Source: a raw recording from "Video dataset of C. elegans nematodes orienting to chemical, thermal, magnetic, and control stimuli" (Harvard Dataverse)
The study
The authors filmed groups of worms in chemical, thermal, magnetic and control conditions to compare their migration strategies, using centroids tracked by machine vision.

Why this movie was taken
It is one of many repeat assays, not chosen for what it shows. Nominally 20-30 wild-type (N2) day-1 adults were placed together in a droplet at the centre of a 10 cm square of agar; they can crawl away only once it is absorbed, at an unrecorded time. Coils apply a 0.65 gauss field; its onset and its direction in the image are unknown. There is no fluorescent marker: worms are small bright curves in a single greyscale view. Frames are 5 s apart, 360 in all, about 30 min (inferred; no printed clock). Only about the central 36 mm is seen, roughly 56 µm/pixel (inferred). Body undulations are not resolved, clumped worms merge, and worms may leave or re-enter the view. Background subtraction and dimming of static features also dim worms that stay put and leave dark halos around clumps. Fixed rings, dots or marks are taken to be plate features, reflections or pen marks.

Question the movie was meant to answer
How do worms released together at the centre move over time in an Earth-strength magnetic field, and is there any common heading?

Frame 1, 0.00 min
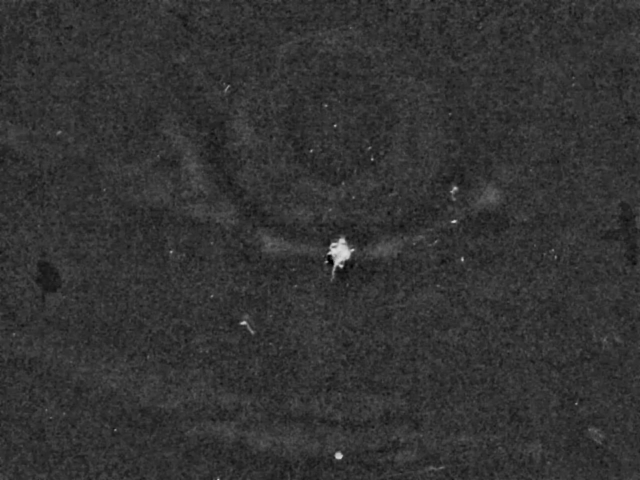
The system is a group of adult *C. elegans*, nominally 20-30, each about 1 mm long, released together on bare agar. Each worm crawls on its side: motor neurons contract dorsal and ventral body-wall muscle alternately, and the bending wave pushes against the thin water film that holds the animal to the gel. Worms usually explore by runs broken by reversals and sharp turns, and sensory neurons can bias those turns or curve the runs toward a preferred heading. Other work has implicated the AFD neurons in magnetic orientation (PMC4525075), though this is contested. The assay asks whether an Earth-strength field gives these worms a common heading or whether they simply scatter.

Most of the group is probably still gathered at the release point, where bodies merge into a compact mass only one to two worm lengths across. Short projections break its outline, and one process about a worm long extends from its edge, probably an animal starting to leave or lying partly outside. Surface tension of leftover liquid may still be holding the others, but one frame cannot show this. A thin curve about 6 mm away and a short bent body about 7.5 mm away on the opposite side could both be early leavers; the small scattered specks are too short to call worms. No heading can be judged yet.

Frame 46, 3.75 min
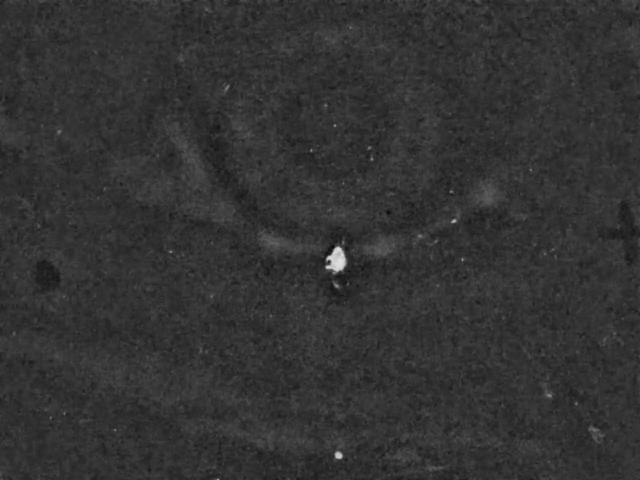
Most of the group still has not dispersed, but the worms inside the clump are active. Its outline keeps reforming, with projections extending and withdrawing, as expected if bodies bend and slide past one another without getting clear. The long process has gone, and the clump is more compact and its centre has shifted by roughly half a worm length. Residual liquid is probably still holding them, since swimming bends give little grip for escape; mutual entanglement could do the same.

The few free worms, by contrast, already crawl at full pace, so whatever holds the rest acts only at the clump. The distant thin curve was a worm: it swept round the clump to the ring side at about 0.25 mm/s, then turned in and reached the clump by about 1.4 min. A worm on the opposite flank turned in place for most of the first minute, moved out, lingered again between about 1.5 and 2 min, then ran in a long arc and now lies about 14 mm from the clump. Near 2.5 min another worm came off on the ring side, made a short arc and was back by about 3 min; a short curved body beside the clump now could be leaving or returning. Leavers that turn back or curve this strongly show no common heading.

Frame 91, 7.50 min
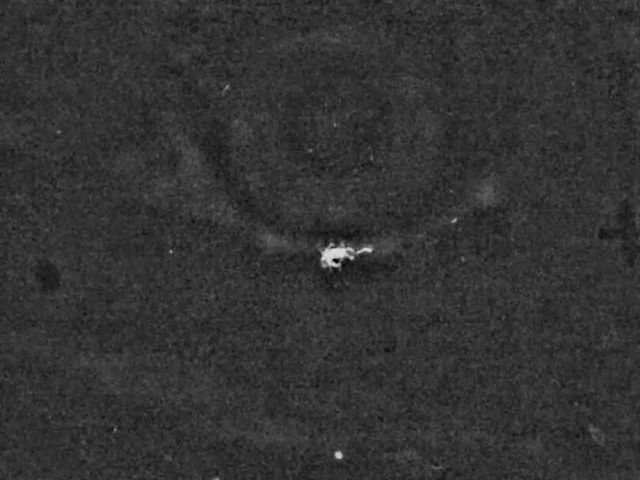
The clump is starting to loosen, probably because the last liquid is soaking into the agar around it and bodies there are gaining grip. For most of the interval it stayed about as compact as before, with bodies bending out and back at its edge. Within the last 40 s it has spread to almost two worm lengths across, with an open gap between bodies and short ends protruding on several sides. One worm now lies almost clear, about a body length beyond the edge. Similar extensions have been withdrawn before, so sustained dispersal is not yet established; shifting entanglement could also open the group briefly.

The distant worm did not simply crawl away. It inched outward until about 4.25 min, turned and ran about 3 mm back inward, then turned again near 4.65 min and ran about 6 mm outward at 0.2 mm/s until it was lost at the edge. Its small net displacement therefore came from turning, not from slow crawling. Another worm came off the clump near 5.25 min, lingered within about 3 mm of it, and was back by about 6.2 min. The emerging worm points a different way from the distant one, so there is still no evidence of a common heading.

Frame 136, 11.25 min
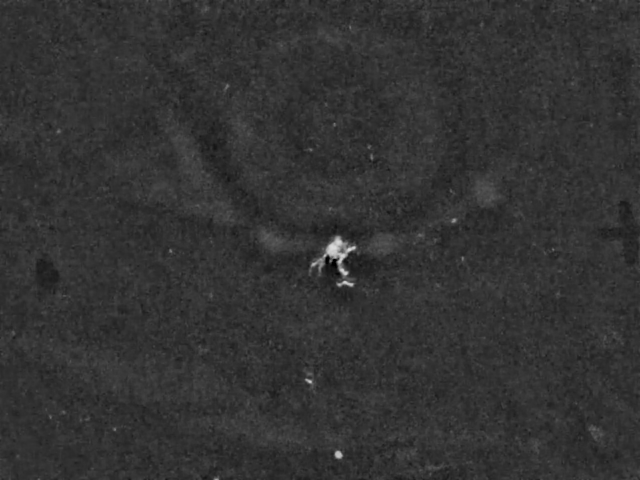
Worms are now getting free of the clump more often, but most of the group remains at the release point. Some leavers only skirt it: two circled within about 3 mm on different sides and were back by about 8.4 min. The release is still uneven: the clump spread, drew back into a compact mass around 10.7 min, then opened again. Long projections now extend from its side away from the ring mark. A worm that came off there near 10.8 min went out a short way, turned, and now lies just beyond them, its body bent in a shallow wave suited to crawling.

Two worms went farther on that side, mixing runs with turning. The first ran out, stayed within about 2 mm from roughly 9.5 to 10.2 min, then ran on at nearly 0.2 mm/s until it was lost about 12 mm out. The second left near 10.2 min at about 0.18 mm/s, then turned through a loop about 3 mm across at 0.2 mm/s without stopping. Both are already at ordinary crawling speed, so grip on the open agar does not limit them. The farther excursions favour this side, but so few animals, shaped by how the clump opens, do not establish a common magnetic heading.

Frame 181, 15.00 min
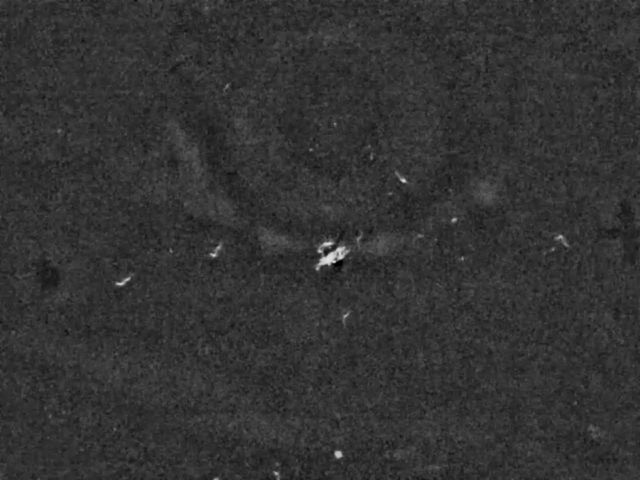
Dispersal is now sustained: worms keep getting clear of the clump and crawling across the agar, though a substantial group remains. About six or seven separate bodies are visible now, after up to nine near 14.2 min and two or three at 11.25 min. This fits further loss of liquid at the release point, with surface tension giving way to traction on a thin film; gradual untangling could add to it. The clump still reforms, and is now stretched out with a curved body partly separated along its side.

The free worms run fast and scatter in several directions. The worm that had been looping away from the ring ran about 14 mm past the clump to the far flank by 12.25 min, near 0.27 mm/s, then turned sharply and ran off that side. Another paused about 5.5 mm out around 12.5 min, then ran 11 mm the same way at 0.25 mm/s, while a fresh leaver took its place, paused until about 13.3 min and went farther out. On the opposite flank a worm swept a wide curve instead of holding a course. Two now lie roughly 12 mm out on opposite sides, and others lie both beyond the ring mark and away from it. The earlier lean away from the ring therefore looks weaker, and no common heading is evident.

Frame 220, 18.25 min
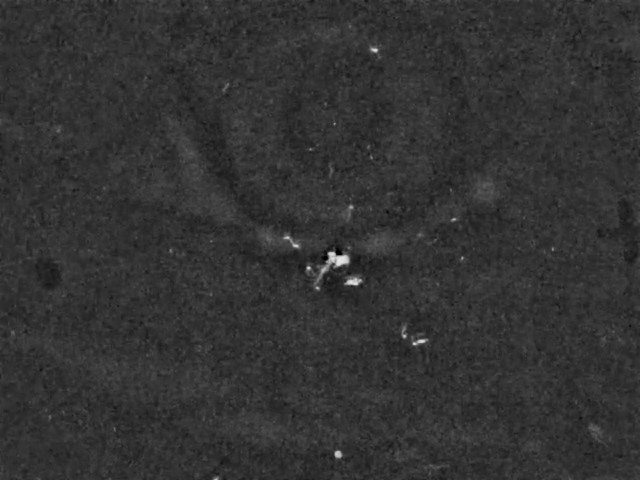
The clump is now shedding worms on several sides, and those that get clear crawl at ordinary speed. Its core has shrunk to about one worm length, with a long, thin extension and a small separate group, perhaps two overlapping bodies, beside it. Around 16.7 min it opened into bodies on nearly every side, as expected once the remaining liquid no longer pulls them together, although overlap still hides how many are left.

Free worms mostly cover about 0.1-0.2 mm/s from moment to moment, within the usual range for crawling on bare agar and no faster than the worms that left earlier. More worms are therefore free because the clump is letting go, not because crawling has sped up. One, if correctly followed, swept a wide arc from the far flank to the area beyond the ring, then slowed after 17.2 min. Such a curve argues against a fixed heading in that animal. Others reached the opposite edge, where one turned back for about a minute before it too was lost, probably leaving the view, while one or two now lie about 6 mm out, away from the ring. The group is still scattering without a common heading.

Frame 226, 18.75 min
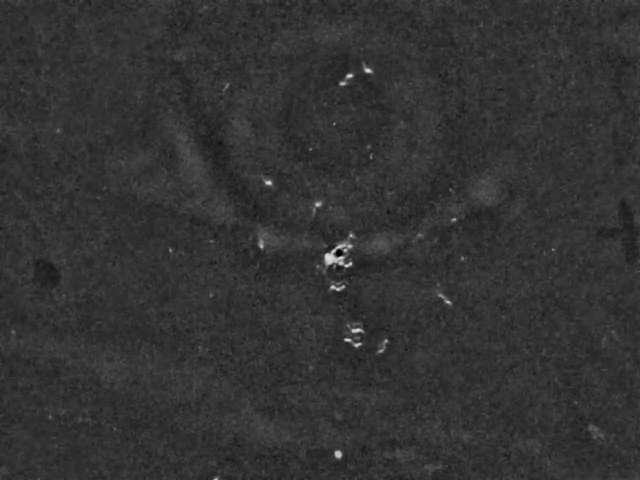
The worms that have broken free are now alternating straight runs with turns, and these turns keep several of them close to the release point. One of the overlapping pair beside the clump ran almost straight outward at about 0.17 mm/s, and another covered a similar distance beyond the ring. On the side away from the ring, one worm turned back at about 18.4 min, while its neighbour curved through a loop roughly 2-3 mm across. A third worm on the flank also turned and then slowed. In other work, worms search locally in this way for about 15 min after leaving food, then turn less (PMC4358340), and interneurons such as AVA drive the reversals (PMC6944407). These worms have been off food longer than that, so local search is only one possible cause. Whether these turns began as reversals is unresolved.

Worms are still leaving the clump: three probably got clear in these 30 s, on both the ring side and opposite it, so about ten separate bodies are visible. The remaining bodies have opened into a loop, although background subtraction may exaggerate its gap. Nearby worms head in opposing directions, with no common heading.

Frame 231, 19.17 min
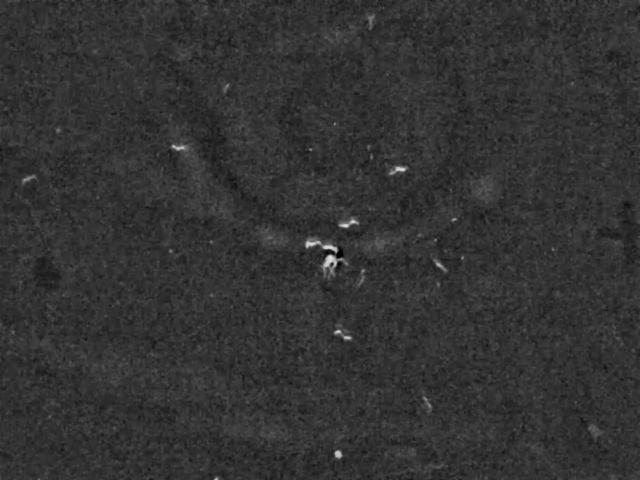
The free worms are now mostly running at full speed, covering about 0.2 mm/s net, with turns redirecting only some of them, so the group spreads while individuals keep crossing the release area. On the ring side, two worms ran about 5 mm in opposite directions. A third came in from the flank and passed the clump without rejoining it, which argues against the clump strongly attracting that worm. A fourth ran outward on the side away from the ring, and another entered from the far flank heading inward, so leaving the view is not always permanent.

Other worms interrupted their runs. One on the opposite flank slowed, then retraced its short path and continued past its starting point, as expected from a reversal, though its head is unresolved. Another beside the clump barely moved, probably pausing.

The clump drew in, then extended toward the ring, where a worm is probably emerging but still touching; slender bodies protrude on the other side. Headings remain opposed, with no shared direction.

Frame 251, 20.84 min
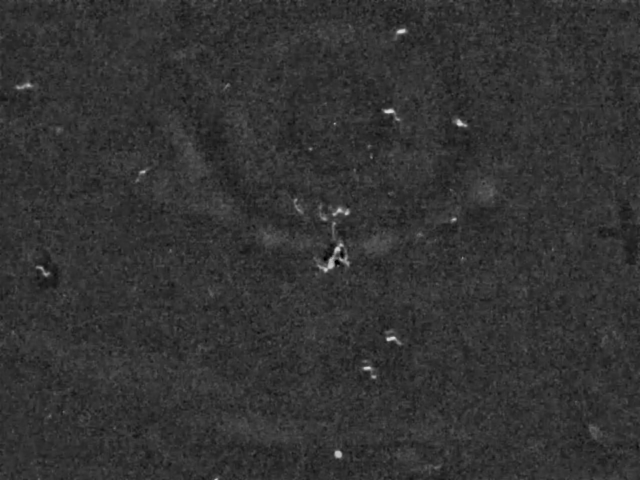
The remaining clump is now coming apart mostly toward the ring, with worms probably leaving one after another. The body that was emerging there has likely pulled clear by 19.75 min. From 20.0 min a slender extension lengthens into a branching chain, then separates by 20.84 min into three or four bodies a worm length or two from the core. A worm near the clump at 20.25 min may have joined this chain, so not every body need be a new leaver. The core is now an open lattice of thin bodies, consistent with fewer worms and little liquid left to hold them, though hidden animals cannot be counted.

About twelve separate bodies are visible, the most so far, and most lie on the ring side. That lean could reflect where the clump opens. Beyond the ring, worms change position and orientation between sightings without moving together, two others lie on the opposite side, and one lingers near the far flank. This is uneven scatter; a shared magnetic heading is not shown.

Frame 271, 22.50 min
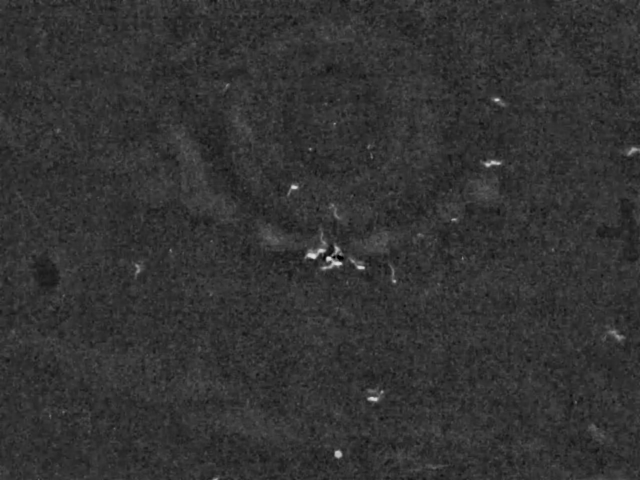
The clump is loosening without steadily emptying, because worms that break free do not all leave its neighbourhood. The chain on the ring side separated by 21.09 min. Two of its bodies probably curved round to one flank of the clump instead of running outward, and by 21.92 min a body on that flank touched the clump again, perhaps a return. The core drew in, opened into radiating arms, and now extends on several sides, with bodies separating at both flanks. The outlet toward the ring was therefore temporary, as expected from chance untangling on nearly drained agar.

Farther out, one worm, if correctly followed, ran about 13 mm toward the opposite flank's edge at roughly 0.25 mm/s. Another, on the first flank, stayed within about 3 mm for over a minute, probably turning repeatedly.

Four distant worms now lie toward that opposite flank and only one toward the first, where another probably left the view. This new lean could be directional, but so few animals and such losses cannot show a magnetic heading.

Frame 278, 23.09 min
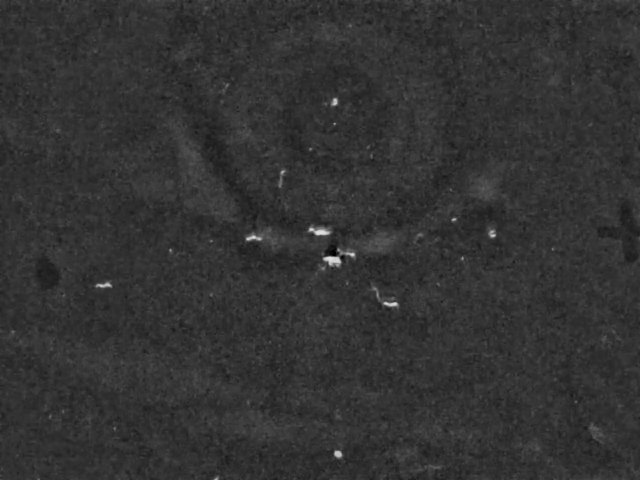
The clump has shed several more worms and is down to a core about one worm length across, with a single body extending toward the opposite flank. Its arms separated between 22.50 and 22.84 min, freeing perhaps three worms on the ring side and first flank; hidden bodies still cannot be counted.

The free worms are mixing runs with turns. On the side away from the ring, one worm ran outward while another ran inward at about 0.2 mm/s. They came close around 22.84 min, so identities could have swapped, but both then moved inward and now nearly touch, so one must have turned back. Beside the clump, two worms that had moved toward the ring have probably met as one turned back. Another on the far first flank lingered about 20 s, then ran outward.

The lean toward the opposite flank was temporary: two worms there were lost at the edge, probably leaving the view, and the others took different courses. One turned away from that edge and now looks too faint to follow, while the other curved back inward. Headings remain mixed, with no magnetic alignment evident.

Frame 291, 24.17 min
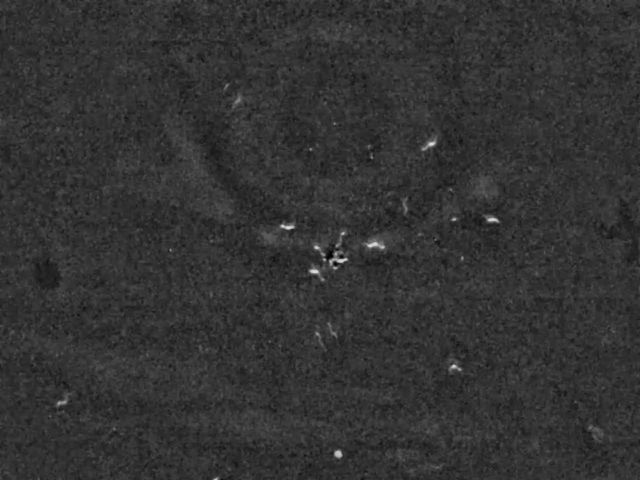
The free worms are mixing long runs with turns and brief contacts, so they spread apart without sharing a course. On the ring side, two worms running at about 0.2 mm/s toward the opposite flank met near 23.84 min, then parted within 10 s. If they simply crossed, one kept running outward while the other curved back inward, so touching neither held them together nor aligned them. Another worm farther out reversed its course around 23.5 min and ran toward the first flank.

On the first flank, a worm lingered about 20 s, then ran steadily away from the ring. One on the opposite flank made a short excursion and probably returned. A third, on the side away from the ring, swept in an arc that ended heading inward.

The clump is now a sparse lattice with radiating arms, and about eleven bodies are separate. One has probably just left toward the opposite flank. Simultaneous runs in different directions still give no sign of a common magnetic heading.

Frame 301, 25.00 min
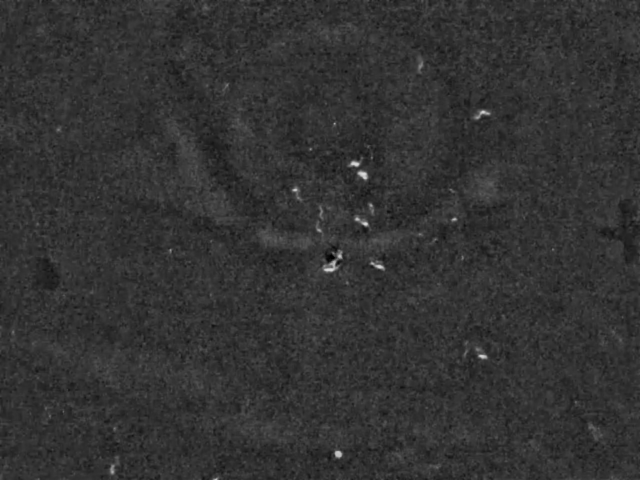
The clump has lost most of its radiating arms, and the core is now about one worm length across. By 24.42 min several bodies had separated on the ring side, probably including animals that were those arms, and some moved farther toward the ring. Loss is still not one-way: a worm beside the clump crawled out about 2 mm on the side away from the ring, lingered and turned, and was back at the clump by about 24.9 min.

Elsewhere worms redirect within seconds. Of two lying side by side away from the ring, one ran inward to the clump's flank by about 24.4 min, while the other ran outward, then curved back. It drew close behind a worm that had itself retraced its path, and the two briefly moved side by side across that flank, keeping about 9-10 mm from the clump; with just two animals, this could be coincidence. Beyond the ring, a worm ran about 7 mm toward the opposite flank at 0.2 mm/s and now nearly touches another. One near the first flank's edge slowed.

About twelve bodies are separate, mostly on the ring side, but their runs still diverge and cross. Such position bias can follow from local release and turning, so no common heading is shown.

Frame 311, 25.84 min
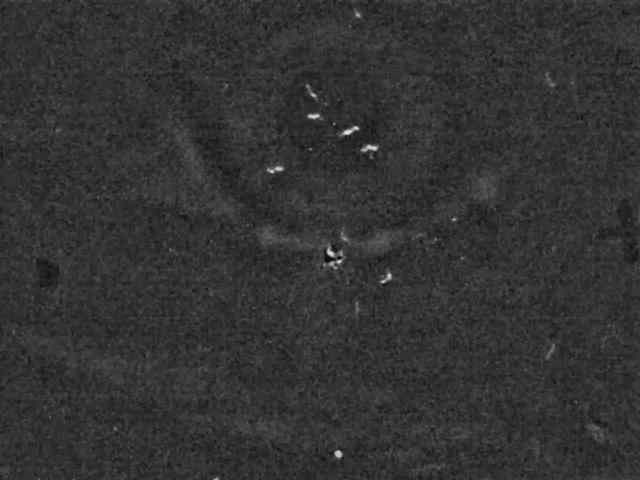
The free worms briefly converge beyond the ring, but their independent runs soon spread them apart again. By about 25.6 min, four lay within roughly 2-3 mm of each other; 15 s later they had separated, pointing in different directions. Crossing paths explain this better than lasting attraction, though brief contact responses are possible.

Two worms that had paired away from the ring also split by 25.17 min. One moved outward, then turned, while the other ran about 7 mm toward the clump at 0.2 mm/s and reached the area just beside it, where it met another worm. On the other flank, two worms left and turned back: one vanished, probably rejoining the clump, and the other passed back along the ring side and now lies at the clump's edge there.

Around 25.7 min, the clump extended away from the ring and probably released a worm. It remains about one worm length across, so exchange continues. Another worm ran outward past the ring at a similar speed. These opposed runs still show no common heading.

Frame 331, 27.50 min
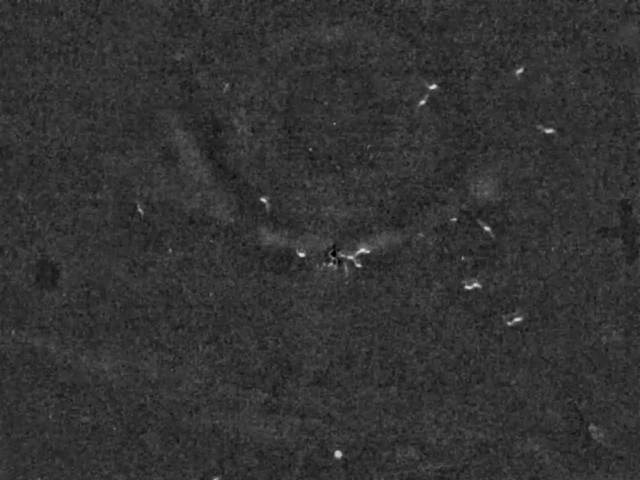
The free worms have shifted toward one flank, giving the strongest lean so far. The cluster beyond the ring dispersed, and one of its worms probably ran almost straight toward that flank, about 10 mm at 0.15 mm/s. A second, on the side away from the ring, turned back near 26.9 min, then ran about 6 mm the same way. Seven of ten separate bodies now lie on that side.

Their paths still differ, however. One worm reached that flank, turned sharply and ran away from the ring, while another curved out along the other flank, where two more now lie near the clump. Independent turns and losses at the edge could produce this lean; a weak magnetic bias is possible but untested here.

Near 26.7 min the clump thickened as nearby worms disappeared, suggesting returns. The core is now a thin lattice with a forked extension of probably two or three bodies toward the favoured flank, so release may add to the asymmetry.

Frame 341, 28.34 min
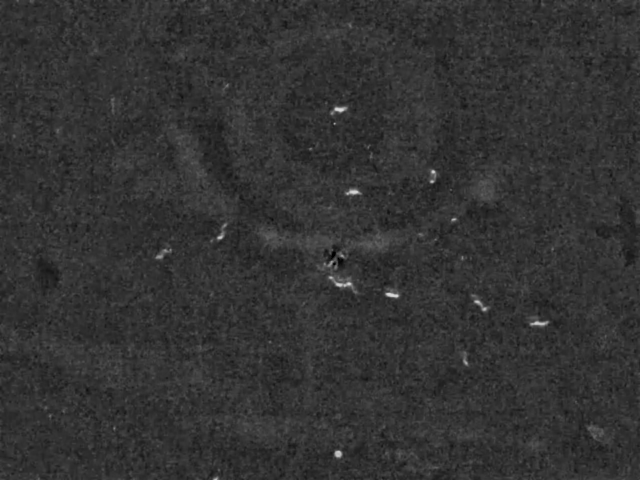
The strong lean toward one flank has not held, because the worms that made it up took separate courses. One ran outward to that flank's edge and has probably left the view. Another, if correctly followed, swept back inward about 7 mm at roughly 0.2 mm/s, then slowed into a tight hook, probably a turn. Two worms lying together beyond the ring parted: one crawled toward the opposite flank, while the other paused, compact, then probably turned toward the clump. Meanwhile a worm on the opposite flank ran outward about 8 mm at 0.2 mm/s. These paths make a shared magnetic heading less likely, though a weak bias remains untested.

The forked extension largely drew in, but one worm separated and is now crawling toward the formerly favoured flank. Two bodies, probably overlapping, now lie just beyond the clump, away from the ring. The core looks sparse and mostly dark; background subtraction can leave such a dark trace, so few worms may remain.

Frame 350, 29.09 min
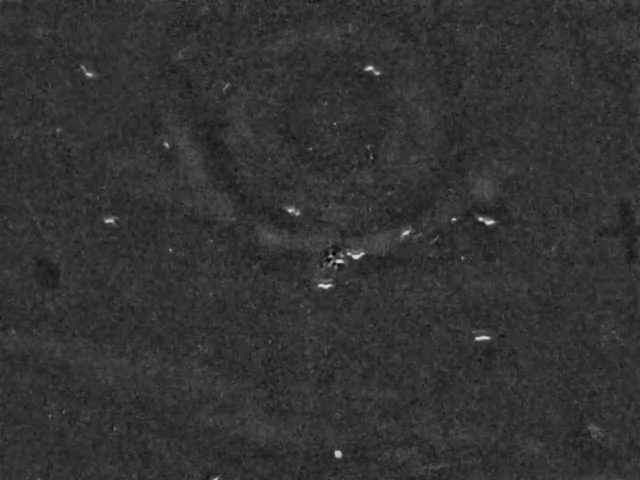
Worms are turning back toward the release point almost as readily as they run away, so the formerly favoured flank no longer dominates. The hooked worm beyond the ring moved about 3 mm outward at about 0.14 mm/s, became compact near 28.7 min, then reversed its course and ran toward the clump at about 0.2 mm/s, as expected after a deep reorienting turn. On the same flank, one worm swept an arc toward the ring before bending inward, and another ran outward, then turned back near 28.7 min. Two more were lost at that flank's edge by about 28.9 min, which also thinned the group there.

On the opposite flank, a worm lingered about 15 s, then ran outward about 6 mm at a similar speed. The overlapping bodies beside the clump separated by 28.6 min. The worm that had just left probably turned back and met one of them; two bodies now lie at the clump's edge, though identities are uncertain there.

The core's dark pattern barely changed until then, supporting a mostly residual trace, though inactive worms could remain. About ten separate bodies lie on both flanks with mixed headings, consistent with individual search and no evident magnetic alignment.

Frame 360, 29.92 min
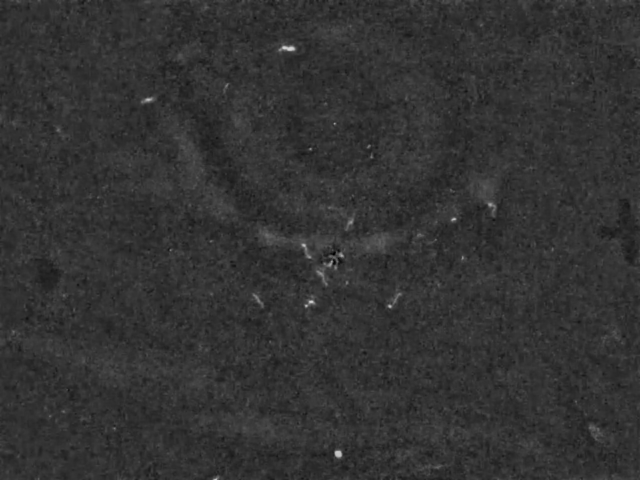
At the end of the recording, the worms are still moving in and out of the release area rather than leaving on a shared course. By 29.34 min, a worm had run in and touched the clump from one flank, and another probably joined from the side away from the ring. Others then came clear: one projected toward the ring at 29.67 min and was free about 5 s later. These may be returners leaving again, so the core could still be nearly empty.

Farther out, one worm came about 3.6 mm inward beyond the ring, turned near 29.5 min, then ran outward at a similar 0.15 mm/s. Another also turned then, heading inward at nearly 0.2 mm/s, while a third ran about 8 mm outward and was lost at the edge.

Six of roughly nine separate bodies lie within 5 mm of the clump. Local search would keep worms close, but it usually wanes about 15 min after food is removed (PMC4358340), so a lingering odour or the loss of far-ranging worms at the edges could also explain this. Over the half hour, scatter replaced confinement, but no common magnetic heading became evident; a weak bias would need full tracks and controls.

